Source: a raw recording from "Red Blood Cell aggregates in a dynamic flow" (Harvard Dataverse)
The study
Human red blood cells in their own plasma are sheared by a co-flowing stream in a microchannel, and aggregates are detected automatically. The collection covers two samples (#6 at 23 °C, #11 at 37 °C, so sample and temperature are confounded), three hematocrits and five flow rates, one recording each.

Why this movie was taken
It is the sample #11, 37 °C, 15% hematocrit, 35 µL/hr condition (listed shear rate 20.0/s; listed rates do not always follow flow rate). Transmitted light, 20X, single panel cropped to the blood layer; entraining fluid above, wall below, flow right to left (all inferred). Only the authors' processed version exists: tint is not a stain or identity but codes detected size in each frame, indigo/blue (smallest) through cyan, green, yellow and orange to red (largest); order inferred, limits unknown. Touching or overlapping cells may be tinted as one object. Small black circles appear to mark centroids; motionless specks are probably dirt. 60 frames, 0.125 s apart, 0 to 7.4 s, subsampled from 160 frames/s, so individuals may not be trackable. About 0.54 µm/pixel (inferred). No stimulus; time since flow onset unknown.

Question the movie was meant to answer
What sizes of red blood cell objects are detected in this flow condition, where do they lie in the layer, and does this vary over time?

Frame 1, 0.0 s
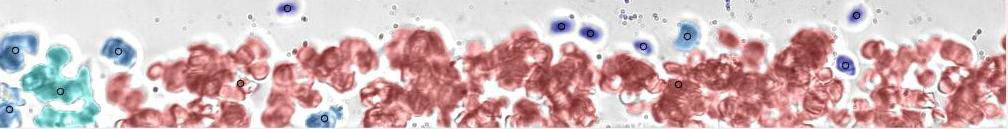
Human red blood cells, suspended in their own plasma, are being dragged along a channel wall by a faster fluid stream on the other side, so the layer is sheared. These cells have no nucleus and are flexible discs about 8 µm wide. In other work, plasma proteins, chiefly fibrinogen, draw them face to face into reversible stacks (rouleaux), by bridging or depletion, while shear pulls the stacks apart. The recording samples that balance at 15% hematocrit and a modest listed shear rate, asking what object sizes exist and where.

At this moment the balance appears to favour clustering. Most cells lie in a lumpy, gap-riddled band against the wall, and the detector assigns nearly all of it to the largest size class. Only two centroids mark that class, so one object apparently runs for hundreds of micrometres; this is probably many aggregates touching or overlapping in projection rather than one bonded mass. Closely packed, roughly parallel cell edges in the close-up fit stacking but do not prove adhesion. Single cells or very small groups, the smallest class, lie mainly along the border with the entraining fluid, where cells are sparse. Intermediate clusters sit mostly at the downstream end, where plasma gaps separate them. One frame cannot show whether aggregates are forming or breaking.

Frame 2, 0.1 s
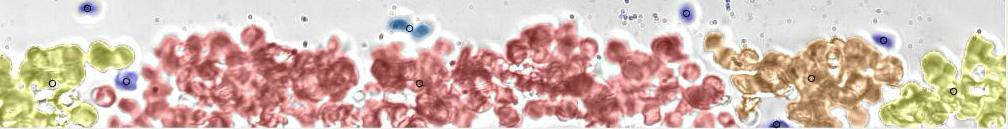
The sheared layer is moving downstream and new cells replace up to about a quarter of the view per frame, so transport explains part of the shift in size classes; the rest must be gaps opening or closing in projection, not proven break-up. If I have matched the isolated cells in the entraining fluid correctly, they moved roughly 90–100 µm in 0.125 s, about 0.73–0.8 mm/s. Cells nearer the wall should lag, which is what shears the clusters.

The band is now split: one largest-class object still spans about 340 µm, but a narrow plasma gap, clear in the close-up, separates it from a somewhat smaller cluster upstream, and intermediate clusters lie at both ends. The upstream gap lies where the layer was continuous one frame earlier, so it probably opened in view. Such thin gaps decide class, which supports touching aggregates rather than one bonded mass.

Two cells counted separately at 0.0 s are probably the pair now detected as one small object above the layer. They may have drawn together, but proximity alone could merge them, so adhesion is unproven.

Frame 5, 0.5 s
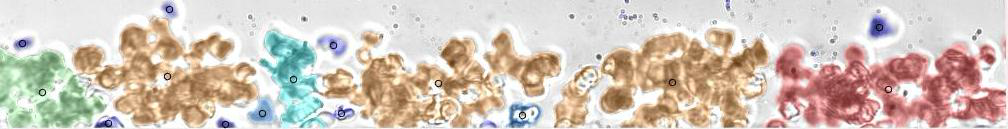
The cell layer goes from linked end to end to visibly broken by plasma gaps. At 0.3 s one largest-class object spans the whole view, about 540 µm; by 0.5 s three second-largest clusters and smaller ones fill most of the band, with the largest class only at the upstream end. One isolated cell in the entraining fluid can probably be followed throughout at about 0.74 mm/s, so much of the layer has been replaced and looser stretches may simply have been carried in. The cells at 0.3 s were joined at several places by thin bridges, so shear may also have opened some gaps, but I cannot match enough cells to show rupture.

Single cells and small groups now also lie in plasma pockets beside the wall, so the entraining-fluid border is not their main location, as first noted. Some wall-side objects may be clusters cut off by the crop. Whether they are detached cells or cells that never joined a cluster is unclear.

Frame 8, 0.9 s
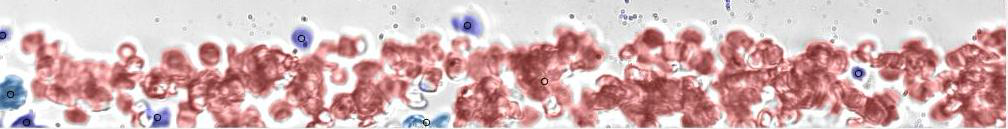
The cell layer goes back from separate clusters to one nearly continuous network. By 0.6 s two largest-class objects cover most of the view. At 0.8 s one of them spans about 410 µm, and at 0.9 s a single object runs about 520 µm. Full-length linkage has now appeared, broken and returned within 0.6 s. Most likely denser stretches are being carried in, while uneven speeds across the layer press neighbouring clusters together or overlap them in projection. True growth by bonding cannot be excluded. The close-up at 0.9 s shows two cell masses that count as one object, although a plasma pocket separates them except at a bridge.

One isolated cell above the layer can probably be followed through the interval at about 0.6 mm/s, slower than the cell tracked earlier. It briefly changes class at 0.8 s without clear growth, so small class shifts need not mean aggregation. Few small objects remain; they lie along the fluid border, by the wall and, in one case, in a pocket inside the layer.

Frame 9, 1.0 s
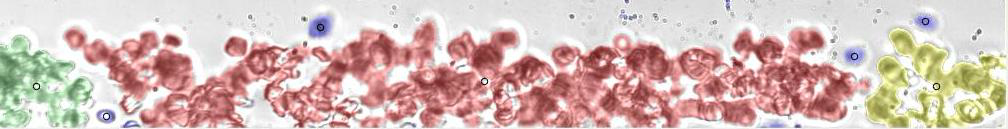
The long network has again lost its ends: the largest-class object still spans about 420 µm, but plasma gaps separate it from intermediate clusters downstream and upstream. The isolated cell above the layer that best matches between frames moved about 78 µm, or 0.63 mm/s. At that speed, the fluid-facing part of the upstream cluster was probably out of view at 0.9 s, so it more likely arrived separate than broke off.

The downstream cluster is different. Its cells probably belonged to the full-length object, so a weak link may have opened as faster cells moved past slower ones nearer the wall. I cannot match cells well enough to tell shear separation from a lost overlap in projection. The close-up compares different cells, so it does not show one cluster growing. Both end clusters are cut by the crop, so their true sizes may be larger. The few small objects lie above the layer, beside the wall and at the upstream gap.

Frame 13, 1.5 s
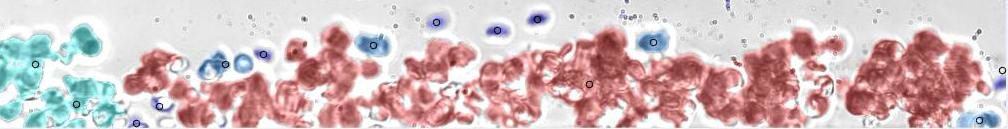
Neighbouring cell clusters separate and link up again faster than flow can replace them. The largest-class object shortens to about 330 µm by 1.1 s. At 1.4 s plasma gaps divide the layer into several sizeable clusters, with the largest class only upstream, yet by 1.5 s one object spans about 460 µm.

One isolated cell above the layer can be followed throughout at about 0.53 mm/s, or 65 µm per frame; others at similar heights are faster, up to about 1.1 mm/s. Cells inside the layer move about 0.8–1.1 mm/s, so the last step brought in roughly 100–140 µm of new layer. Most of the long object was therefore already in view as separate clusters, so my 0.9 s emphasis on denser stretches being carried in was too strong. Clusters probably touched or overlapped in projection as layers slid at different speeds. In other work rouleaux usually take seconds to build, so new adhesion is less likely.

At 1.5 s, single cells and small groups lie mainly along the fluid border, with others in gaps near the wall.

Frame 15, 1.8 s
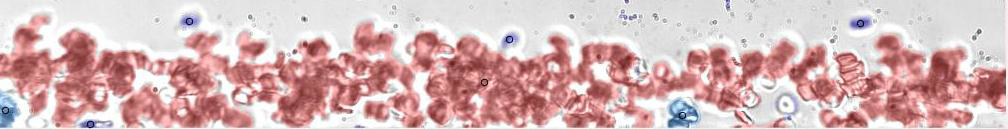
The cells again join into one object across the whole view, about 540 µm, after the largest-class object shortens to about 390 µm at 1.6 s with intermediate clusters at both ends. This repeats the earlier swings, so it gives no evidence of steady aggregate growth.

The isolated cells above the layer do not travel as a group. Matched by height, a pale one keeps to about 0.53 mm/s through 1.8 s, while two others probably move about 1.1–1.2 mm/s from 1.5 to 1.6 s and overtake it. Cells at similar height but different speed probably lie at different depths in the channel, so cells that look adjacent in projection can slide past each other without touching. The same sliding inside the layer could join and part clusters in the image.

Within the upstream part of the long object at 1.8 s, several cells lie face to face like a short rouleau, fitting true stacking locally; its neighbours may merely touch or overlap. Small objects are few: isolated cells in the entraining fluid, others near the wall, including a ring-shaped cell in a plasma pocket.

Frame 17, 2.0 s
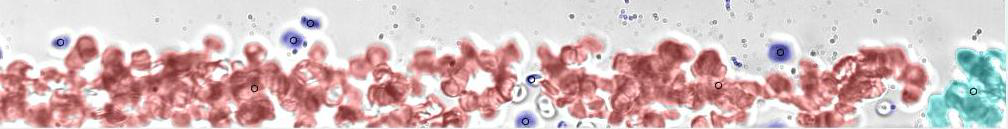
The cells show how speed varies through the channel, and uneven motion probably opens a weak link in the full-length object. Two isolated cells above the layer keep their heights in consistent matches: the outer moves about 1.18 mm/s, the one nearer the layer 0.93–1.0 mm/s. Ring-shaped cells in the wall-side plasma pocket probably move only 0.52–0.63 mm/s, as expected beside a wall. Yet a third isolated cell, at the same height as the fast outer one, moves only about 0.54 mm/s up to 1.9 s, probably because it lies nearer the channel floor or roof.

By 1.9 s the layer forms two largest-class objects, and by 2.0 s these span roughly 280 and 210 µm. The gap appears to travel with that pocket, which cells bridged on its fluid side at 1.8 s. Faster cells probably drew away from slower ones, though lost overlap in projection would look the same. The upstream intermediate cluster probably arrived from outside; the crop cuts it, so it may be larger. Two small objects lie close together above the layer but remain separate, so proximity need not mean adhesion.

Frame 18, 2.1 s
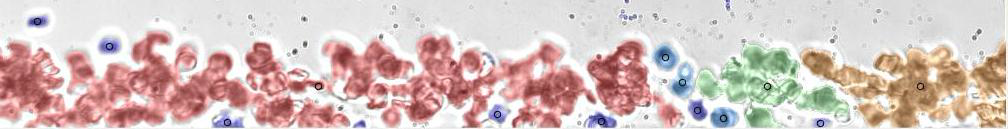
The plasma gap that split the cell layer has closed while still in view, so linkage here did not depend on new cells arriving. At the measured speeds it should lie well downstream, yet the largest class is now one object of about 350 µm. A narrow link beside a plasma pocket probably rejoined the clusters by contact or by overlap in projection; new adhesion is unproven.

Shear also separates the two isolated cells that lay close together. The outer cell probably moved about 1.17 mm/s and the one nearer the layer about 0.8 mm/s, widening their spacing roughly threefold, so they were neighbours rather than an aggregate.

Upstream, the cluster previously cut by the crop is probably the mid-sized one now fully in view, so its higher size class need not mean growth. Small objects occupy the adjoining gap across the layer's depth and others line the wall; whether shear released them is unclear.

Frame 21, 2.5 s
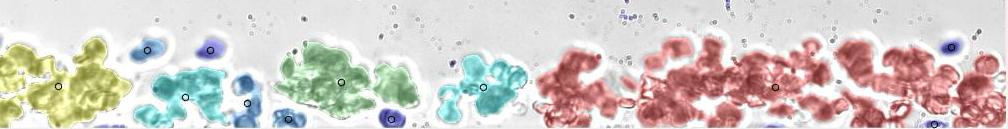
The cell layer comes apart into separate clusters with plasma gaps reaching the wall, mostly because a looser stretch, already arriving at 2.1 s, is carried through. By 2.3 s intermediate clusters fill most of the view. At 2.5 s the only largest-class object is upstream. It spans about 250 µm, against 175 µm for the part visible at 2.4 s, and the crop cuts it both times, so this probably reflects more of it entering rather than cells joining. Downstream, two clusters may be remnants of the largest-class object there at 2.4 s, but I cannot match their cells securely. One match for an isolated cell gives about 0.84 mm/s, but a neighbouring candidate gives about 0.57, so its speed is not settled.

At 2.4 s the close-up gives the clearest rouleau so far: a curved row of face-to-face cells, about 20 µm long and one cell diameter wide, linking larger masses. This supports true stacking in some links. Shear may be bending it, though its fate is untraceable. Single cells and small groups lie above the layer, near the wall and in gaps.

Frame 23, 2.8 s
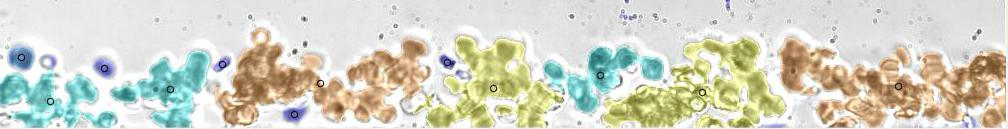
The cell layer keeps breaking into mid-sized clusters, and this time part of the break probably happens in view. At 2.6 s the largest-class object spans about 205 µm; by 2.8 s none remains, only clusters up to about 120 µm, the upstream one cut by the crop. Three fluid-facing lobes of the 2.6 s object seem to reappear at 2.8 s in the same order and spacing, shifted about 95 µm (0.76 mm/s), but in separate clusters. Shear probably opened thin links between them, though projection gaps would look the same. The lobes themselves hold their shape, so cells within clusters stay together better than the bridges between them do.

Isolated cells lying in the hollow between two lobes at 2.6 s may be among those counted as a small cluster there at 2.8 s, so joining and separation may occur together. The close-up's large cluster consists of newly arrived cells. Single cells lie mainly along the fluid border, with a few near the wall; some pale ring-shaped cells go uncounted, so the smallest class is probably underestimated.

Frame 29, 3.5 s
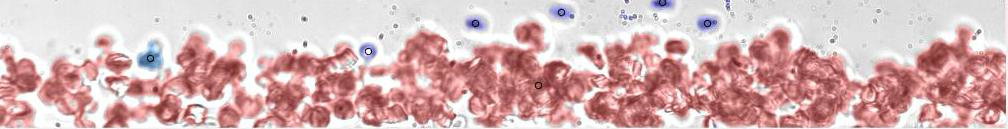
The mid-sized clusters give way to one object running the full view, about 540 µm, mainly because a denser stretch of the cell layer is carried in. A largest-class object enters upstream at 2.9 s (about 305 µm, cut by the crop), and this class then spreads downstream.

The links remain fragile. The front of a cluster cut by the crop at 3.3 s probably moves about 100 µm by 3.4 s (0.8 mm/s). At that speed, the roughly 310 µm object ahead of it probably splits in view, leaving an intermediate cluster between two largest-class ones. By 3.5 s all are linked. Uneven motion probably opens and closes these contacts, though overlap in projection remains possible; such quick reversal makes firm bonding throughout unlikely.

Isolated cells matched by height move about 0.7–0.97 mm/s, but not consistently faster farther out. The outermost one, at the edge of the crop, is slower (0.74 mm/s) than another about 10 µm closer to the layer (0.9 mm/s), so unseen depth sets cell speed as well as height. At 3.5 s four single cells or tiny groups lie well out in the entraining fluid, probably carried in.

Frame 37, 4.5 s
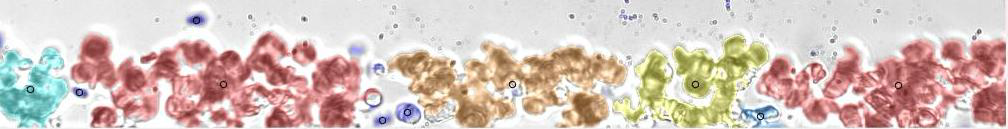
The cell layer is linked over all or nearly all of the view from 3.5 to 4.1 s, interrupted at 3.8 s, when two largest-class objects of about 310 and 235 µm meet without joining. A dense stretch is probably passing: four lobes on the fluid-facing edge keep their order and spacing from 4.0 to 4.1 s, moving about 80–85 µm (0.65 mm/s), so cells within each lobe hold together.

Small groups near the layer are absorbed. A small cluster at 3.9 s and a single cell at 4.0 s probably each become a lobe of the long object one frame later, by contact or overlap in projection; adhesion is unproven.

The layer first breaks at 4.3 s, not at its incoming end but in the middle: an intermediate cluster about 95 µm long stands apart between two largest-class objects. The full-depth gap on its upstream side lies where the layer was continuous at 4.1 s, so it probably opened in view. At 4.4 s looser clusters also arrive from upstream, and by 4.5 s clusters of about 80–155 µm and smaller ones fill the view. The gap midway at 4.5 s probably opened in view too, around a wall-side pocket, but cell matching here is weak.

An isolated outer cell travels 0.92–0.97 mm/s from 4.1 s, faster than the lobes.

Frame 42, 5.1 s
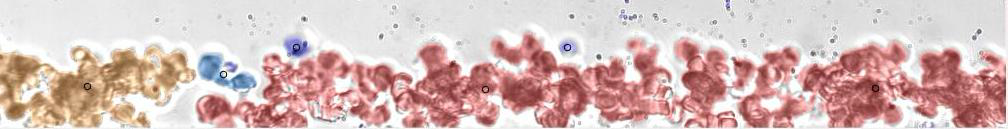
Links between cell clusters keep forming and failing without steady growth, and the layer ends dense but not continuous. By 4.6 s the two middle clusters of 4.5 s, about 125 and 85 µm, have probably joined into one largest-class object. By 4.8 s its loose upstream end seems to have become two small clusters, the isolated cell above moving about 0.7 mm/s, though cell matches within the layer are weak. At 4.9 s intermediate clusters again stand between largest-class objects, and by 5.0 s the layer is two of these.

The last step is clearer. A fluid-facing small cluster moves about 113 µm (0.9 mm/s) from 5.0 to 5.1 s and stays separate although larger clusters lie close on both sides, so crowding does not guarantee joining. It loses its outermost lobe, which may be the isolated cell now above the layer just upstream; that match gives only about 0.6 mm/s, so part of the cluster may have been overlap in projection. The object just downstream shifts at about the cluster's speed and drops one class, most likely because more of it has left the view. Wall-side cells below the small cluster seem to switch from that object to the upstream one, so a thin contact probably opened downstream as another closed; overlap in projection could do the same.

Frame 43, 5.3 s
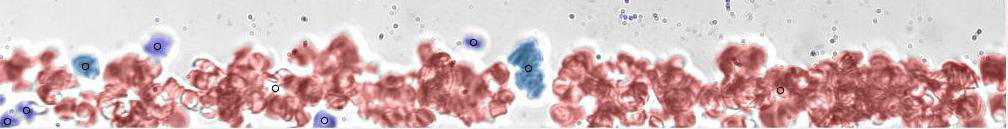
The cell layer still runs as two largest-class objects, but a full-depth plasma gap now parts them. At 5.1 s only a thin break separated this class. At the recent 0.9 mm/s, flow would carry that break to about where the wide gap now lies, so faster and slower cells probably pulled it open rather than rupturing a continuous mass.

A small cluster, about 20 by 30 µm, spans the outer part of the gap without touching either side. It may be a piece of the old junction, whose cells held together as weaker links opened. The close-up compares different cells, so it does not show the detachment itself.

Downstream, the second-largest cluster was about 100 µm long in view, so flow alone could have removed nearly all of it; its loss is not break-up. One isolated cell above the layer keeps its height and moves about 75 µm (0.6 mm/s). The other at 5.1 s has no secure match, so it may have met a lobe or come to overlap one. Small objects also now lie beside the wall, perhaps exposed or newly detached.

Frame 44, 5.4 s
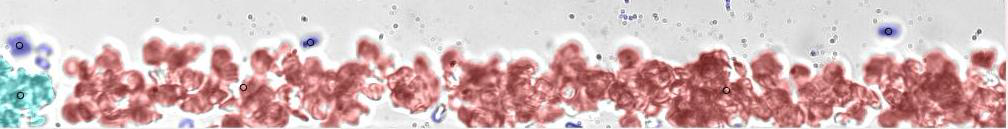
The full-depth plasma gap mostly closes while still in view, and the small cluster inside it stops being separate. Even at 1.1 mm/s both would remain within view, yet only a slit now parts two largest-class objects, about 200 µm long downstream and 300 µm upstream, the latter cut by the crop. The small cluster has probably become part of one of them, by contact or overlap in projection; adhesion is unproven. The slit lies only about 50 µm downstream of where the gap was, whereas an isolated cell at the fluid border moved about 88 µm (0.7 mm/s), and cells inside the layer usually move faster still. It is therefore more likely a new opening than the old gap narrowed.

An intermediate cluster now stands apart at the downstream end. It probably belonged to the long object, attached by the thin neck there at 5.3 s, so one weak link may have opened as another closed. The crop cuts it, so its class is a minimum.

Pale ring-shaped cells beside the wall, one in the slit, lack centroids and may go uncounted.

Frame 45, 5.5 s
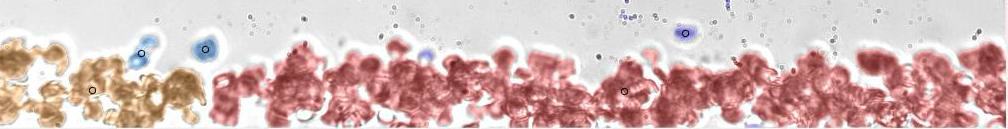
The two largest parts of the cell layer are mostly carried downstream, with little sign of new linking. The largest-class object now spans about 425 µm and the crop cuts it, so its growth from 300 µm is mainly more of it entering. The cluster ahead fell from about 200 to 110 µm in view and dropped a class, mainly because its front left the frame, so this is not break-up.

The gap between them most likely is the slit of 5.4 s, carried about 126 µm (1.0 mm/s), the usual speed of cells in the middle of the layer. A slit that closed while a new one opened just downstream would look the same, because the cells beside it change too much to match. Border cells are slower: an isolated cell moves about 110 µm (0.88 mm/s) and another, at a slightly lower height, about 88 µm (0.7 mm/s), so depth as well as height probably sets their speed.

One rounded lobe near the slit probably reappears as the small object hovering above the layer, also at about 0.7 mm/s. It lags the cells beneath it, so its earlier link may have been only overlap in projection; shedding by shear is possible too.

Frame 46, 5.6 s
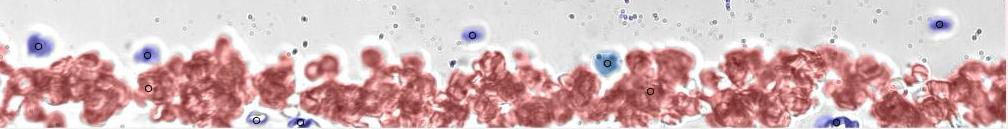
The cell layer opens one contact, so one largest-class object becomes two without any loss of cells. At 5.5 s the object ran upstream unbroken; at 5.6 s a slit parts pieces of about 160 and 375 µm, both cut by the crop. At any speed from 0.5 to 1.1 mm/s the slit site lay inside that object, so it probably opened in view, by shear or by lost overlap in projection. The older downstream gap has most likely just left the view, since it needed to travel only about 110 µm; closure cannot be excluded.

The isolated outer cell moves about 114 µm (0.92 mm/s), while the small object above the old gap moves about 90 µm (0.72 mm/s). That object drops a class without visible splitting; it is two-lobed and about 14 µm wide, perhaps two overlapping cells. It stays separate from the layer and lags the older gap, which fits a cell that never bonded as well as one that was shed. Wall-side cells now counted singly may be newly exposed.

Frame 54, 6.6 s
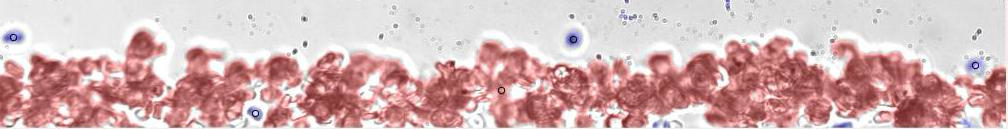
The cell layer is nearly continuous at both 6.0 and 6.6 s, about 540 µm as one object, but its links fail and return in between. By 6.1 s two gaps isolate clusters of about 125 µm, cut by the crop, and 65 µm from a largest-class object of about 355 µm; by 6.3 s all are linked again. A full-depth gap at 6.5 s likewise closes by 6.6 s while, at measured speeds, still in view. Contact or overlap in projection explains such quick reversal better than new bonding throughout. A small fluid-side cluster at 6.5 s may become a lobe of the long object one frame later. The cells now fill a thinner layer more completely than at the start, so neighbours have fewer plasma pockets to keep them apart.

One isolated cell travels 0.86–0.95 mm/s from 6.1 s. A rounder cell at nearly the same height moves only 0.47–0.52 mm/s from 6.3 s, probably closer to the channel floor or roof. Speed thus depends on unseen depth as well as height.

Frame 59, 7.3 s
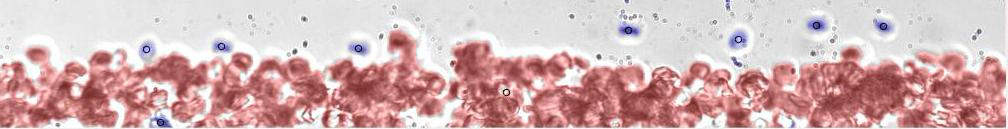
The cell layer again goes from one object to several and back to one of about 540 µm, so its links stay labile even though the layer is now densely packed. A full-depth gap at 6.8 s probably travels about 90 µm by 6.9 s (0.7 mm/s). The cluster ahead of it drops class mainly because its front leaves view. By contrast, the roughly 320 µm object at 7.0 s probably splits in view: its front, bounded by plasma pockets, becomes a separate cluster of about 115 µm at 7.1 s. The gap behind that cluster should still be in view at 7.3 s, yet all is linked, by contact or overlap in projection.

The slow, round outer cell continues at 0.51–0.59 mm/s to 7.1 s, against 0.83–0.91 mm/s for others at similar heights, supporting the role of unseen depth.

At 7.3 s seven single cells or tiny groups lie above the layer, against three at 6.6 s. Several probably arrived from upstream; shedding is possible but unseen.

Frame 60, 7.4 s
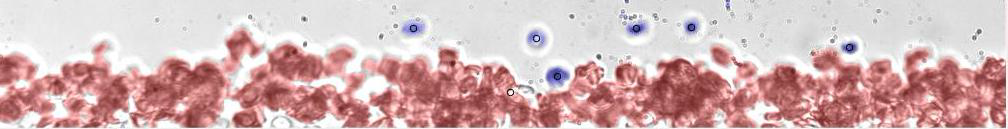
The cell layer keeps its full-length linkage, one largest-class object of about 540 µm, while small objects move at its edge. Four outer isolated cells keep their order and heights and move 97–115 µm (0.77–0.92 mm/s); a tall fluid-facing lobe probably moves about 86 µm (0.69 mm/s). The downstream pair of that quartet spreads apart while the upstream pair draws closer, so spacing alone does not show adhesion.

A cell that lay just above the layer should still be in view but is no longer separate; it has probably met a lobe or overlaps one. Meanwhile a small object now sits in a hollow on the layer's edge. It was probably part of the long object, so exchange may run both ways, though neither contact nor shedding is resolved. The close-up shows different cells arching around a plasma pocket, so the object is still a porous network.

Over 7.4 s, linkage flickered from frame to frame but also drifted one way. From the first to the last quarter of the recording the layer thinned from about 42 to 35 µm, cells came to fill about 82% of its projected area instead of 70%, and the largest class rose from about 72% to 91% of detected area. Closer packing gives more contacts and more overlap, so this is not proof of stronger adhesion. Small objects lay mostly along the fluid border.

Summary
Human red cells in plasma form a crowded layer that a faster stream drags along the channel wall. Plasma proteins are known to stack such cells reversibly (PMC5554189), while shear pulls them apart. Here cells formed compact clusters joined by thin bridges, and linkage through those bridges kept changing. Objects of about 520–540 µm, essentially the whole view, appeared at 0.3, 0.9, 1.8, 3.5–3.6, 3.9–4.1, 6.0, 6.3–6.4, 6.6 and 7.3–7.4 s. Between them plasma gaps divided the layer, most fully at 2.8 s, when no cluster exceeded about 120 µm.

On average, cells next to the wall moved about 0.6–0.7 mm/s and cells about 30 µm farther in about 1.1 mm/s, a shear near 15–18/s, close to the listed 20/s. Isolated cells and fluid-facing lobes were more mixed, about 0.5–1.2 mm/s, probably because they lie at different depths. Incoming dense or loose stretches explain many size changes, but gaps also closed in view (2.1, 5.4 s) and probably opened in view (4.3, 5.6 s). Contact or overlap in projection explains these quick reversals better than new bonding. Beneath this flicker the layer thinned from about 42 to 35 µm and packed more tightly, and full-length linkage became commoner: 3 of the first 28 frames, 11 of the last 32.

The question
Partly answered. The detector found every size from single cells to objects filling the view, where the crop limits size. The largest class occupied most of the wall-side layer in most frames (0.0, 5.4, 7.4 s), and intermediate clusters dominated at 2.8 s. Single cells and small groups lay mostly along or beyond the fluid border, with some in plasma pockets and beside the wall (1.5, 2.8 s). Sizes varied within tenths of a second, and the largest class rose from about 72% of detected area in the first quarter to 91% in the last. Why the layer narrowed is not shown. True aggregate size remains unresolved: touching, overlapping and adhering cells are counted alike, class limits are unknown, and one recording cannot isolate effects of flow, hematocrit or temperature. The same group reports that overlap in depth affects detected sizes and that separate aggregates are hard to distinguish at 15% hematocrit (PMC6053157).

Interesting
1. Lobes kept their order and spacing while links between them opened (2.6–2.8 s, probable) or held (4.0–4.1 s). Compact cores may be adhesive and bridges weak. Moderate confidence. Test: track every cell at the full frame rate and compare bridge lifetimes in plasma with those in a non-aggregating medium.

2. Cells at the same height moved at steady but different speeds: about 0.53 mm/s for one followed from 1.0 to 1.9 s, 1.18 mm/s for another from 1.8 to 2.1 s, and 0.5–0.6 against 0.83–0.91 mm/s at 6.3–7.1 s. The channel in the group's related study is 60 µm deep (PMC6053157), so unseen depth probably matters, and shear on a cluster may differ from the listed value. Good confidence for the speeds, moderate for the cause. Test: depth-resolved velocimetry, or focal sectioning of sparse fluorescent cells.

3. Pale, ring-shaped cells lay beside the wall and in plasma pockets (2.0, 2.8, 5.4 s), often uncounted. They may be single discs seen face-on, cells out of focus, or, less likely, cells that have lost hemoglobin. Low confidence. Test: image hemoglobin absorption near 415 nm at several focal depths, and recount single cells by hand.

